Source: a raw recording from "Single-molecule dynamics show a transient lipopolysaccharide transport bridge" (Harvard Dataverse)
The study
The authors label one subunit of the machine (LptA, B, C, D or E) with a dye and film single molecules by TIRF in bacteria, inferred to be live Escherichia coli. These proteins carry LPS from the inner to the outer membrane. Conditions include induced LptC variants or an LptC-LptA fusion, and inhibition of LpxC (LPS synthesis), each with controls.

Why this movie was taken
It is one of many recordings, here of LptB (grey), the cytoplasmic ATPase of the inner-membrane complex, in inhibitor-treated cells; untreated controls were filmed separately. Subunit and treatment are inferred from file names; tag, exact dye, compound, dose and duration are unknown. No stimulus is given during the movie. TIRF lights only the cell side next to the coverslip; cell outlines are not shown. 150 frames, 0.10 s apart, 0 to 15.2 s, the start of a 51 s recording. Spot-rich 30.7 µm square crop, 0.080 µm per pixel, lightly smoothed, static background subtracted, fixed contrast (brightest objects saturate), no bleach or drift correction. Spots can vanish by bleaching, blinking or leaving the lit zone; some may be dye stuck to the glass. Brightness and spot counts are not comparable between movies.

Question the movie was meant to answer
How do LptB molecules move when LPS synthesis is inhibited, compared with untreated cells?

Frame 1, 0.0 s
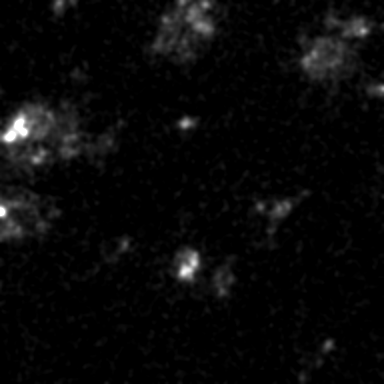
LptB is the cytoplasmic ATPase of the LPS exporter. In structural and biochemical work, two copies sit under LptF and LptG in the inner membrane, and their ATP cycle extracts LPS and pushes it onto LptC. From there, LPS travels along a periplasmic bridge of LptA to LptD/LptE, which inserts it into the outer membrane. A labelled LptB therefore reports on its whole complex. Unbridged, the complex should diffuse in the inner membrane; bridged, it should be held nearly still by the slow outer-membrane partner. Blocking LpxC starves the machine of its cargo, so this recording asks whether LptB stays tethered or is released.

At the start, LptB signal lies in scattered hazy patches a few micrometres across, probably the coverslip-facing sides of single cells or small groups. Within them, the haze fits many overlapping or moving molecules, possibly including LptB not assembled into complexes, while the brighter points could be slower complexes. The saturated cluster in one patch is too bright to read as a single complex and may be several molecules or aggregated label. The lone spot away from any patch could be a sparsely labelled cell or dye on glass. One frame cannot show mobility, so the tethering state remains open.

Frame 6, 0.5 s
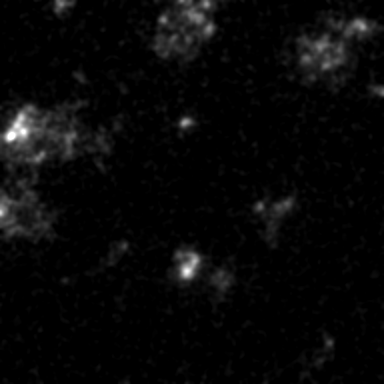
Two kinds of LptB behaviour are beginning to separate. Some LptB signal holds its place: the lone spot stays within about 0.2 µm, a point at the lower border of the large patch persists, and the bright base of the small central patch stays put. Stationary LptB is what a bridge to the outer membrane would produce, but aggregates or stuck dye would also stay still, especially the lone spot.

Elsewhere, the haze within the patches is regrained from one frame to the next while each patch keeps its outline. Inner-membrane proteins typically move a few tenths of a micrometre in 0.1 s, so unbridged complexes could cause this, although camera noise and blinking contribute. Free cytoplasmic LptB would move fast enough to blur into haze.

The saturated cluster loses intensity without dispersing, so its LptB is losing light in place, by bleaching or by blinking. Half a second cannot show which behaviour dominates, or whether the inhibitor caused it.

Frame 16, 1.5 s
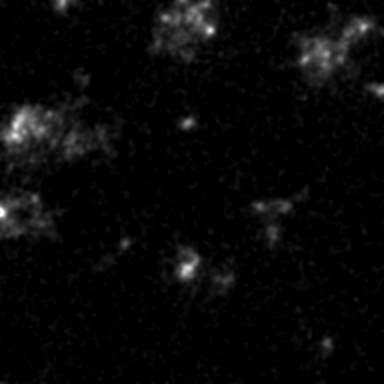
A fraction of the LptB stays confined for about a second. The point at the lower border of the large patch remains within a few tenths of a micrometre, weakens from 1.3 s and is gone by 1.5 s. A freely diffusing inner-membrane complex would typically wander further in that time, so this LptB was probably held, perhaps by a bridge. Its loss in place could be bleaching or blinking, or release into the mobile pool; no departing track is visible.

More LptB now settles into compact points. In the upper-right patch, three emerge from the haze at about 1.1 s, roughly 1 to 3 µm apart, and each keeps within about 0.3 µm to 1.5 s. At the edge of the upper central patch, LptB signal strengthens from about 1.2 s and then holds position. Complexes may have been captured at these sites, but dyes recovering from blinking would look the same.

The saturated cluster dims further without visible spreading, which fits dye loss or blinking in place. Elsewhere the haze keeps regraining, consistent with a mobile pool persisting beside the held LptB.

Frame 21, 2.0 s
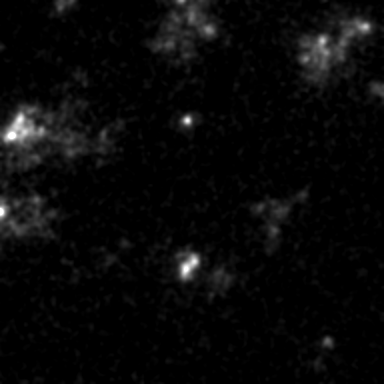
Held LptB and a shuffling haze now show up side by side. In the patch below the saturated cluster, LptB at the upper border stays within about 0.2 µm from 1.5 to 1.9 s, then weakens. The LptB at the edge of the upper central patch has also kept its place since about 1.2 s, though it is dimmer now. In the body of the upper-right patch, opposite the patch's tip, a compact LptB point stands out from about 1.8 s. Some LptB therefore remains confined despite the inhibitor, perhaps by bridges, although small aggregates would also sit still.

Two faint, sparsely labelled areas show a point on top of a streak 1.5 to 2 µm long. In one, the point dims for a single frame at 1.6 s and is back at the same site at 1.7 s; in the other, the point weakens at 1.9 s and leaves the streak. The streaks run along what are probably single cells, so they may be mobile LptB spread over the cell while the points are held LptB whose dye flickers.

The saturated cluster brightens again by 2.0 s, so at least part of its earlier dimming was blinking or movement in and out of the lit zone, not bleaching.

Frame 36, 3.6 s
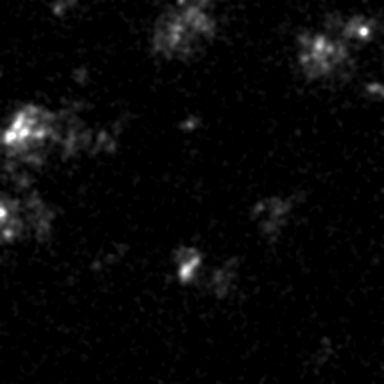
The inhibitor-treated cells contain several confined LptB points at once, alongside the mobile haze. In the upper-right patch, LptB opposite the tip shifts about 0.4 µm between 2.4 and 2.9 s and then stays put, while two of the points that appeared near 1.1 s still hold their sites. LptB at the patch's outer tip stays within about 0.4 µm for 1.6 s, then appears brightest and most compact at 3.6 s. Slower motion would concentrate its signal, but dye recovery or a second molecule could do the same.

In the haze beside the saturated cluster, one LptB spot stands out from about 2.6 s and fades in place by 3.6 s, perhaps a brief hold. Another, farther from the cluster, appears at about 2.9 s and keeps within about 0.2 µm to 3.6 s. All fit bridged complexes, though small aggregates remain possible.

The lone spot drops to about a third of its brightness by 2.2 s, partly recovers at 3.1 s and dims again, so it probably carries blinking dye, possibly more than one.

In the faint area left of the small central patch, a weak point recurs near one site at 2.2 and 3.1 s, alternating with elongated signal, as flickering or moving molecules along one cell would look.

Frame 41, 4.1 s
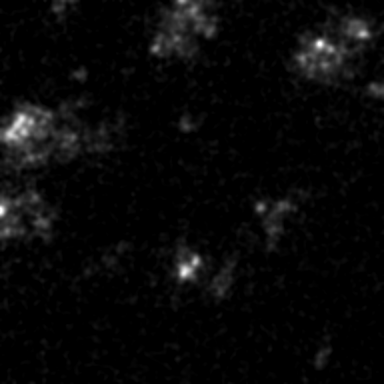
LptB held at fixed sites still coexists with a mobile pool in the inhibitor-treated cells. The clearest case is in the patch above and beside the small central one: LptB at its corner has been there since the recording began and has stayed within about 0.2 µm for some 4 s, while the surrounding haze rearranges every frame. Because neighbouring LptB signal in the same patch changes, stage or whole-cell stillness cannot explain the confinement; a bridge to the outer membrane could, as could a small aggregate.

In the upper-right patch, LptB opposite the tip and at two neighbouring sites also keeps its place, now for about 2 to 3 s. LptB at the tip remains within about 0.3 µm but dims from 3.9 s without a departing track, so I cannot tell release from bleaching or blinking.

In the small central patch, the signal is again split at 4.1 s into two points about 1 µm apart, probably two LptB sites rather than one moving molecule. The broad saturated cluster also rearranges internally without spreading, favouring several flickering or locally moving molecules over one rigid aggregate.

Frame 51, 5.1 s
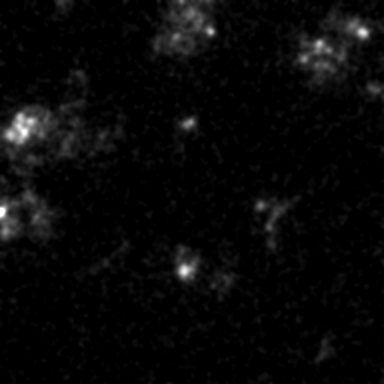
Held LptB again outlasts the shuffling of the mobile pool in the inhibitor-treated cells. At the corner of the patch beside the small central one, LptB has kept within about 0.2 µm for the full 5 s so far, and three points in the body of the upper-right patch have kept their sites for 3 to 4 s. LptB at the tip of that patch changes shape around 4.6 s, then returns bright at nearly its old site. Its earlier dimming was therefore probably blinking, defocus or brief local movement, not permanent release or bleaching, though a second molecule at the site is possible.

In the faint haze extending from the saturated cluster, the weak LptB spot present since about 2.9 s stays near its site, now for some 2 s, and dims around 5.1 s without disappearing. A bridge would hold it this long, as would an aggregate.

Left of the small central patch, LptB signal alternates between a line and weak points along the same axis, supporting molecules distributed or moving within one elongated cell. The lone spot rebrightens in place, as blinking dye would.

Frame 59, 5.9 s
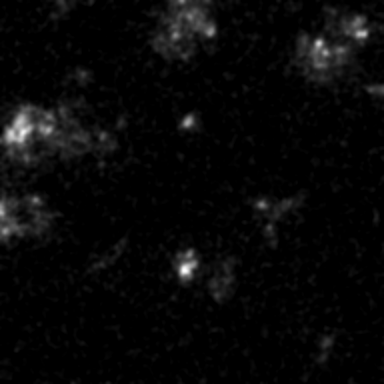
LptB is still being held at several sites in the inhibitor-treated cells, while the surrounding pool keeps rearranging. At the corner of the patch beside the small central one, LptB has now kept within about 0.3 µm for nearly 6 s, long for an unbridged inner-membrane complex. In the upper-right patch, LptB opposite the tip has done so for about 4 s. In the patch below the saturated cluster, LptB at the lower side stays within about 0.2 µm for the full 0.8 s and has been near this site since about 3.5 s. A point at the upper border of the same patch emerges at 5.6 s and is still there at 5.9 s. That could be a complex joining a bridge, but no arriving track is visible, so dye recovery is equally possible.

That patch's brightest LptB, at its cropped edge, fades in place from 5.8 s, by release, bleaching or blinking. At the edge of the upper central patch, LptB dims around 5.5 s and recovers at its old site, favouring blinking. Bridges surviving LPS depletion could explain the persistent holding, as could aggregates.

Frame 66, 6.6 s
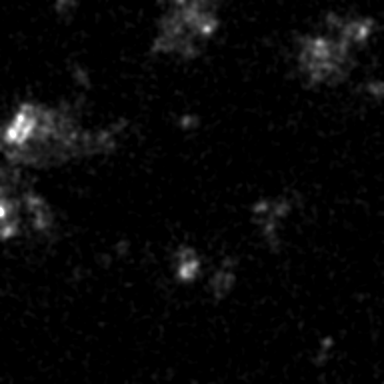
LptB remains confined at several sites in the inhibitor-treated cells, but two holds end. In the upper-right patch, two LptB points about 2 µm apart, each in place since about 1.1 s, are lost within 0.4 s of each other, after 5.8 and 6.1 s, while LptB opposite the tip stays put. Release from bridges would end a hold like this, but no departing track is visible, so bleaching or blinking is as likely.

Signal loss elsewhere is reversible, so a fade is poor evidence of release. In the patch below the saturated cluster, the bright LptB at the cropped edge strengthens again from about 6.1 s at its old site, which makes blinking likelier than release, unless a second molecule took the site. LptB at that patch's lower side stays within about 0.2 µm throughout, extending its hold to roughly 3 s, as a surviving bridge or an aggregate would. The point at its upper border weakens by 6.4 s.

LptB at the edge of the upper central patch dims around 6.0 s and recovers in place by 6.3 s.

Left of the small central patch, LptB signal shifts from a line to weak points along the same axis, again fitting molecules moving or flickering within one cell.

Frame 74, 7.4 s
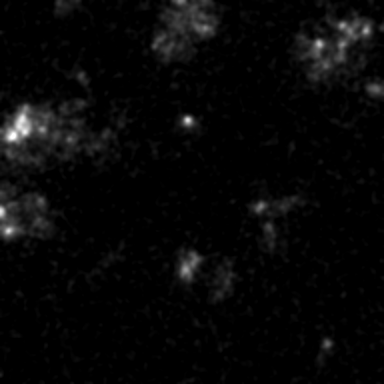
LptB in several inhibitor-treated cells stays confined for seconds, still beside a rapidly shuffling pool. At the corner of the patch beside the small central one, LptB has kept close to its site for all 7.4 s, dimming briefly at 6.7 s. In the upper-right patch, LptB opposite the tip has kept within a few tenths of a micrometre since about 1.8 s, and at the lower side of the patch below the saturated cluster LptB has been held for about 4 s. Bridges that outlast reduced LPS supply could explain such holds, but aggregates or successive molecules at one site could too.

At that patch's upper border, LptB is distinct again at 7.0 s near its old site, but by 7.4 s the weak point lies about 0.5 µm farther along. This could be a complex creeping slowly or a neighbouring molecule lighting up, so it does not show that the earlier fade was only blinking.

LptB at the edge of the upper central patch weakens after 7.0 s without a departing track, which its earlier recoveries make poor evidence of release. The lone spot rebrightens in place from 7.1 s, as before.

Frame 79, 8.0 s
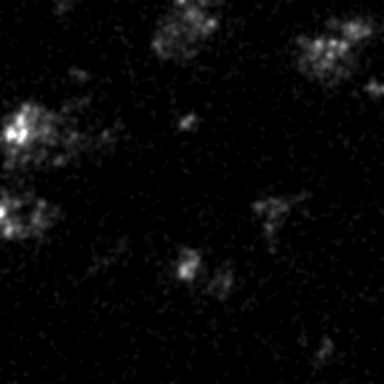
LptB stays held at several sites in the inhibitor-treated cells. In the patch below the saturated cluster, the lower-side LptB has remained near one site for more than 4 s and the shifted upper-border point for about 0.7 s, while the haze between them rearranges. In the upper-right patch, LptB lights up again at about 7.7 s within about 0.25 µm of a site that went dark at 6.1 s. A held complex with blinking dye would do this, as would a new complex at a favoured site. All this fits bridges surviving reduced LPS supply, though aggregates remain possible.

Along the lower border of the large patch, an LptB point appears at 7.7 s and keeps within about 0.25 µm to 8.0 s. That could be a mobile complex being captured, but with no arriving track, dye recovery is as likely.

LptB at the edge of the upper central patch is bright again at 7.7 s, then appears about 0.8 µm away from 7.8 s. A complex may have jumped and stopped, or a neighbour lit up.

LptB at the corner beside the small central patch dims after 7.4 s but holds its place, favouring dye loss or flicker over release. The upper-right tip LptB blurs into haze, leaving movement and blinking unresolved.

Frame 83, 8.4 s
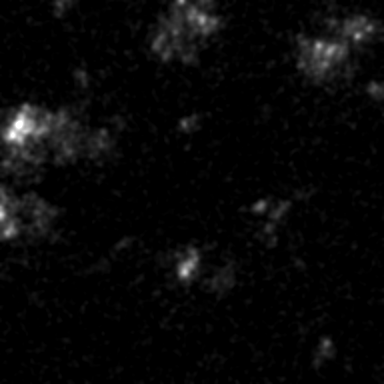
LptB in the inhibitor-treated cells still divides into long-held and short-lived populations. At the corner beside the small central patch, LptB sharpens and brightens again by 8.4 s at its old site, so the dimming after 7.4 s was flicker, and something has kept LptB there for all 8.4 s. LptB opposite the tip of the upper-right patch has been held for about 6.5 s, and lower-side LptB below the saturated cluster for nearly 5 s. Bridges outlasting reduced LPS supply could explain these, as could aggregates.

Other LptB is visible in one place only briefly. The point on the large patch's lower border weakens by 8.2 s and is lost in the haze by 8.3 s, and the upper-border point below the cluster fades after 8.1 s. Neither leaves a departing track, so release cannot be told from dye loss or blinking.

At the edge of the upper central patch, LptB becomes brightest about 0.8 µm from its 8.0 s position while signal remains there, favouring neighbouring sites over one complex hopping. The lone spot settles about 0.4 µm from where it was bright at 7.9 s and dims slightly, so more than one LptB probably contributes to it.

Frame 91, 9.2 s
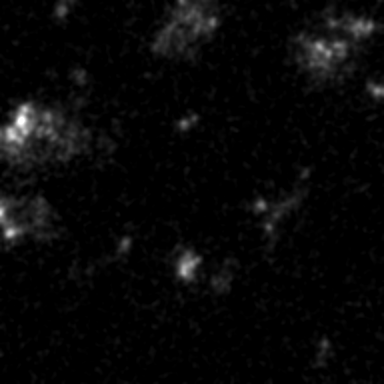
LptB in the inhibitor-treated cells remains held at long-lived sites, and new compact points join them. At the edge of the upper central patch, LptB brightens and stays within about 0.2 µm of the site it reached near 7.8 s. At the upper-right tip, LptB is compact from about 8.5 s, roughly 0.8 µm farther out than the earlier tip site, as if a complex had crept there or a neighbour had lit up.

In the elongated cell beside the small central patch, LptB signal is spread along the axis at 8.7 to 8.8 s, splits into two points at 8.9 s, then concentrates into one compact point near the cell's upper end by 9.2 s. A mobile complex slowing at a bridge would look like this, but the whole cell brightens along with the point, which better fits a dye lighting up.

The corner LptB beside the small central patch has now stayed near its site for all 9.2 s, as a surviving bridge or an aggregate would. Lower-side LptB below the saturated cluster weakens strongly around 8.7 to 9.0 s, then returns bright close to its old site by 9.2 s, favouring blinking over release.

Within the saturated cluster, two points roughly 1.5 µm apart alternate in brightness, supporting several independently flickering LptB molecules.

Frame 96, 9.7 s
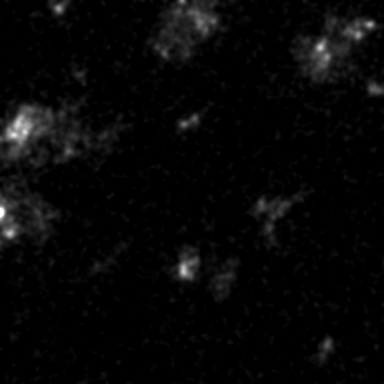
The possible capture in the elongated cell left of the small central patch does not hold. The compact LptB point seen at 9.2 s is mostly gone 0.1 s later, and the signal then returns as a weak point or a line along the cell axis. Molecules moving or flickering along the cell explain it better than an LptB complex stopped at a bridge.

Held LptB persists elsewhere in the inhibitor-treated cells. Below the saturated cluster, the lower-side LptB stays within about 0.2 µm throughout while the haze beside it rearranges, and the LptB at the cropped edge brightens in place. At the upper-right tip, LptB is again compact and stays put from 9.3 s. Because this site lies about 0.8 µm beyond the one that held LptB until about 7 s, it is a shifted complex or a second one, not the earlier hold restored. LptB opposite the tip keeps its own place.

The corner LptB beside the small central patch flickers from 9.3 s and is dimmer at 9.7 s, but what remains is still at the old site. Dye loss at a held complex would look like this.

The lone spot shows two points about 1 µm apart that vary separately, favouring two labelled sites, perhaps in one cell, over a single dye.

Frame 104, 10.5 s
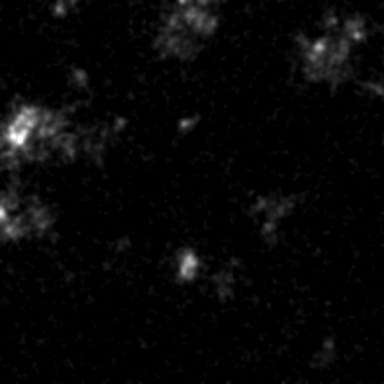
Some LptB loses its compact, held appearance over this interval, while LptB elsewhere stays put. Below the saturated cluster, the lower-side LptB keeps its site until 10.2 s, weakens by 10.4 s and has mostly merged into the haze by 10.5 s, after about 7 s near one place. At the outer upper-right tip, LptB holds until 10.2 s and is gone by 10.4 s. Unbridging could return both to the mobile pool, but no departing track is visible, and the lower-side site has dimmed and recovered before, so bleaching or blinking is at least as likely. In the same upper-right patch, LptB opposite the tip stays within about 0.2 µm throughout, as a surviving bridge or an aggregate would.

The corner LptB beside the small central patch dims stepwise in place and is almost lost by 10.5 s. A long-held site whose dyes bleach one after another would fade like this; release of a single complex should be abrupt.

Left of that small patch, LptB signal alternates between a line and a point near the cell's upper end at 10.0 and 10.5 s, fitting rapid movement within the cell or flicker at a recurring site. Past the end of the haze beside the saturated cluster, a weak LptB point appears from about 10.3 s.

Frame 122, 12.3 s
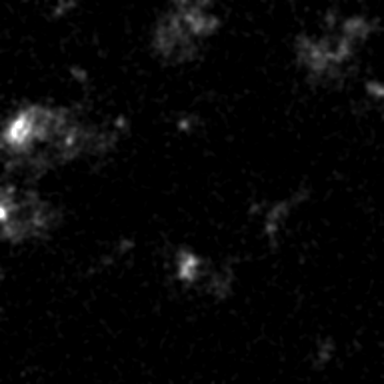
The longest hold ends while others persist. In the upper-right patch, LptB opposite the tip has kept near one site since about 1.8 s, drifting only a few tenths of a micrometre; it weakens after 11.4 s and is lost in the haze by 12.0 s. Unbridging would return it to the mobile pool, but with no departing track seen, bleaching or blinking is as likely. A bright LptB point near the tip at 10.8 s lies about 1.4 µm from the outer tip site that went dark at 10.4 s, at a place occupied since about 8.4 s, so it is a separate site; it too blurs away.

Past the end of the haze beside the saturated cluster, weak LptB stays within about 0.3 µm for the full 1.8 s. LptB at the cropped edge below also persists, fitting surviving bridges or aggregates. The lower-side LptB in that patch has not clearly re-formed, making blinking a weaker explanation for its loss.

Left of the small central patch, LptB in the elongated cell forms a point at the cell's upper end from about 11.2 to 12.2 s, the same place that held a point in the first 2 s. The cell as a whole brightens with it, so a dye lighting up at a recurring site is likelier than a mobile molecule being captured.

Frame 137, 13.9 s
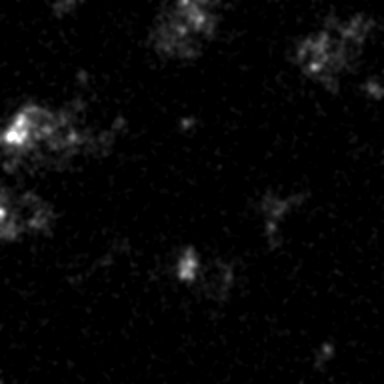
LptB is still confined at several sites in the inhibitor-treated cells, and the gaps in its signal look more like dye flicker than release. At the cropped edge, LptB nearly disappears at 12.9 s, then returns at its old site by 13.4 s, weakens and is bright again at 13.9 s. A complex that had unbridged would be unlikely to return so precisely, though a stationary aggregate would also fit.

Beyond the haze next to the saturated cluster, weak LptB keeps within about 0.3 µm, extending its hold to roughly 3.4 s, as a surviving bridge would. Inside that haze, another point drops out at 13.4 s and reappears within about 0.4 µm, probably the same site.

In the upper-right patch, a compact LptB point stands out from the mobile haze only at 13.9 s, too briefly to call a capture. The elongated cell left of the small central patch again alternates between line and point. The saturated cluster rearranges and brightens locally without spreading, supporting several independently flickering molecules.

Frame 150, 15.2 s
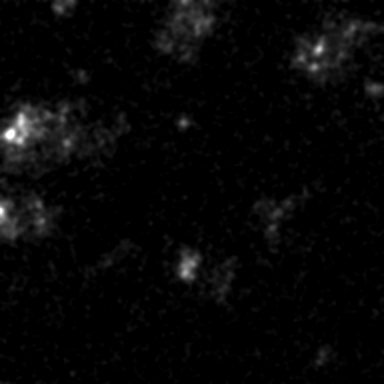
In the inhibitor-treated cells, LptB is now held at two sites in the upper-right patch. The compact point that I called too brief for a capture at 13.9 s stays within about 0.2 µm to 15.2 s, so it is a real hold. A second point, roughly 1.5 µm away, emerges by 14.5 s and keeps its place while the haze around both rearranges. It lies opposite the tip, within about 0.1 µm of where LptB was lost at 12.0 s after its 10 s hold. Such a precise return after a dark gap of more than 2 s favours dye recovery on LptB that never left, or a new complex at the same favoured site, so that loss was probably not unbridging. For the first point, bridging of a mobile complex remains possible, but no arriving track is visible.

LptB at the cropped edge below the saturated cluster dims and returns at its old site by 15.2 s, again favouring flicker. Beyond the haze, the weak LptB fades after 14.5 s, either released or dark.

Across these 15 s, some LptB stays confined despite the inhibitor, alongside what is probably a mobile pool. Whether LPS depletion shifts that balance cannot be judged without untreated cells and full tracking.

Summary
LptB powers LPS extraction beneath LptF and LptG. In other work, LptA bridges that inner-membrane complex to slow LptD/LptE, so a bridged LptB should be nearly still, as when a colicin link to outer-membrane proteins immobilises the inner-membrane protein TolA (PMC5852019).

Here, in the inhibitor-treated cells, many LptB points stayed confined for seconds while surrounding haze rearranged between frames, probably including a mobile pool. In the upper-right patch, LptB opposite the tip held from 1.8 to about 11.9 s, went dark, and was back within 0.1 µm of its last position by 14.5 s. Two neighbours there held from 1.1 s until about 6 s. At the corner beside the small central patch, LptB was present from the first frame and faded in place only between about 9.3 and 10.5 s. Below the saturated cluster, lower-side LptB stayed near its site from about 3.5 to 10.4 s, apart from a dropout near 8.7 s. At the upper-right tip the point shifted about 0.8 µm outward between 6.5 and 8.6 s, by creep or a second molecule. No release or capture track was resolved.

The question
The movie answers partly for treated cells, and not for the comparison. LptB appears mixed: some is confined for seconds, with apparent diffusion mostly of about 0.01 µm²/s or less (an estimate that selects slow molecules), and the rest is probably mobile. Only one to two tenths of the haze's fine structure carries over from one frame to the next, but noise and blinking contribute, so I cannot give a bound fraction. Holds of 3 s or more also occur in two untreated recordings and in two other treated ones; labelling and contrast differ too much to compare their numbers, so a long hold is not itself an effect of the inhibitor. In other work, blocking LpxC leads to loss of LptA and LptD, suggesting that the bridge comes apart without its cargo (PMC8727689). The holds seen here could be bridges that survived partial depletion, aggregates, or complexes confined by something else. Deciding needs matched untreated cells, tracking, and a measure of how far LPS was depleted.

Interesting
1. LptB repeatedly goes dark and returns at the same site, notably opposite the upper-right tip (lost at 12.0 s, back by 14.5 s) and at the cropped edge (12.9–13.9 s). Most apparent releases here are therefore probably blinking. Recurrence is fairly certain, its cause is not: long-lived bridges with blinking dye, preferred docking sites and aggregates all fit. Two-colour LptB/LptD imaging, bridge-defective mutants and fixed-cell blinking controls would separate these.

2. In the elongated cell left of the small central patch, an LptB point recurs at the cell's upper end (0–1.9, 9.2 and 11.2–12.2 s) over a faint streak along the cell. The whole cell brightens with the point, which favours a dye lighting up over capture of LptB already visible in the streak; confidence is moderate. Sparser labelling, faster exposures and an assembly-defective LptB would test it.

3. The saturated cluster dims until about 1.8 s, recovers by 2.1 s, and its points brighten separately without spreading. Several LptB molecules are likely; whether they form a functional cluster, an aggregate or crowded cells is unknown. Bleaching-step counts, cell outlines and co-imaging LptF and LptD could tell.

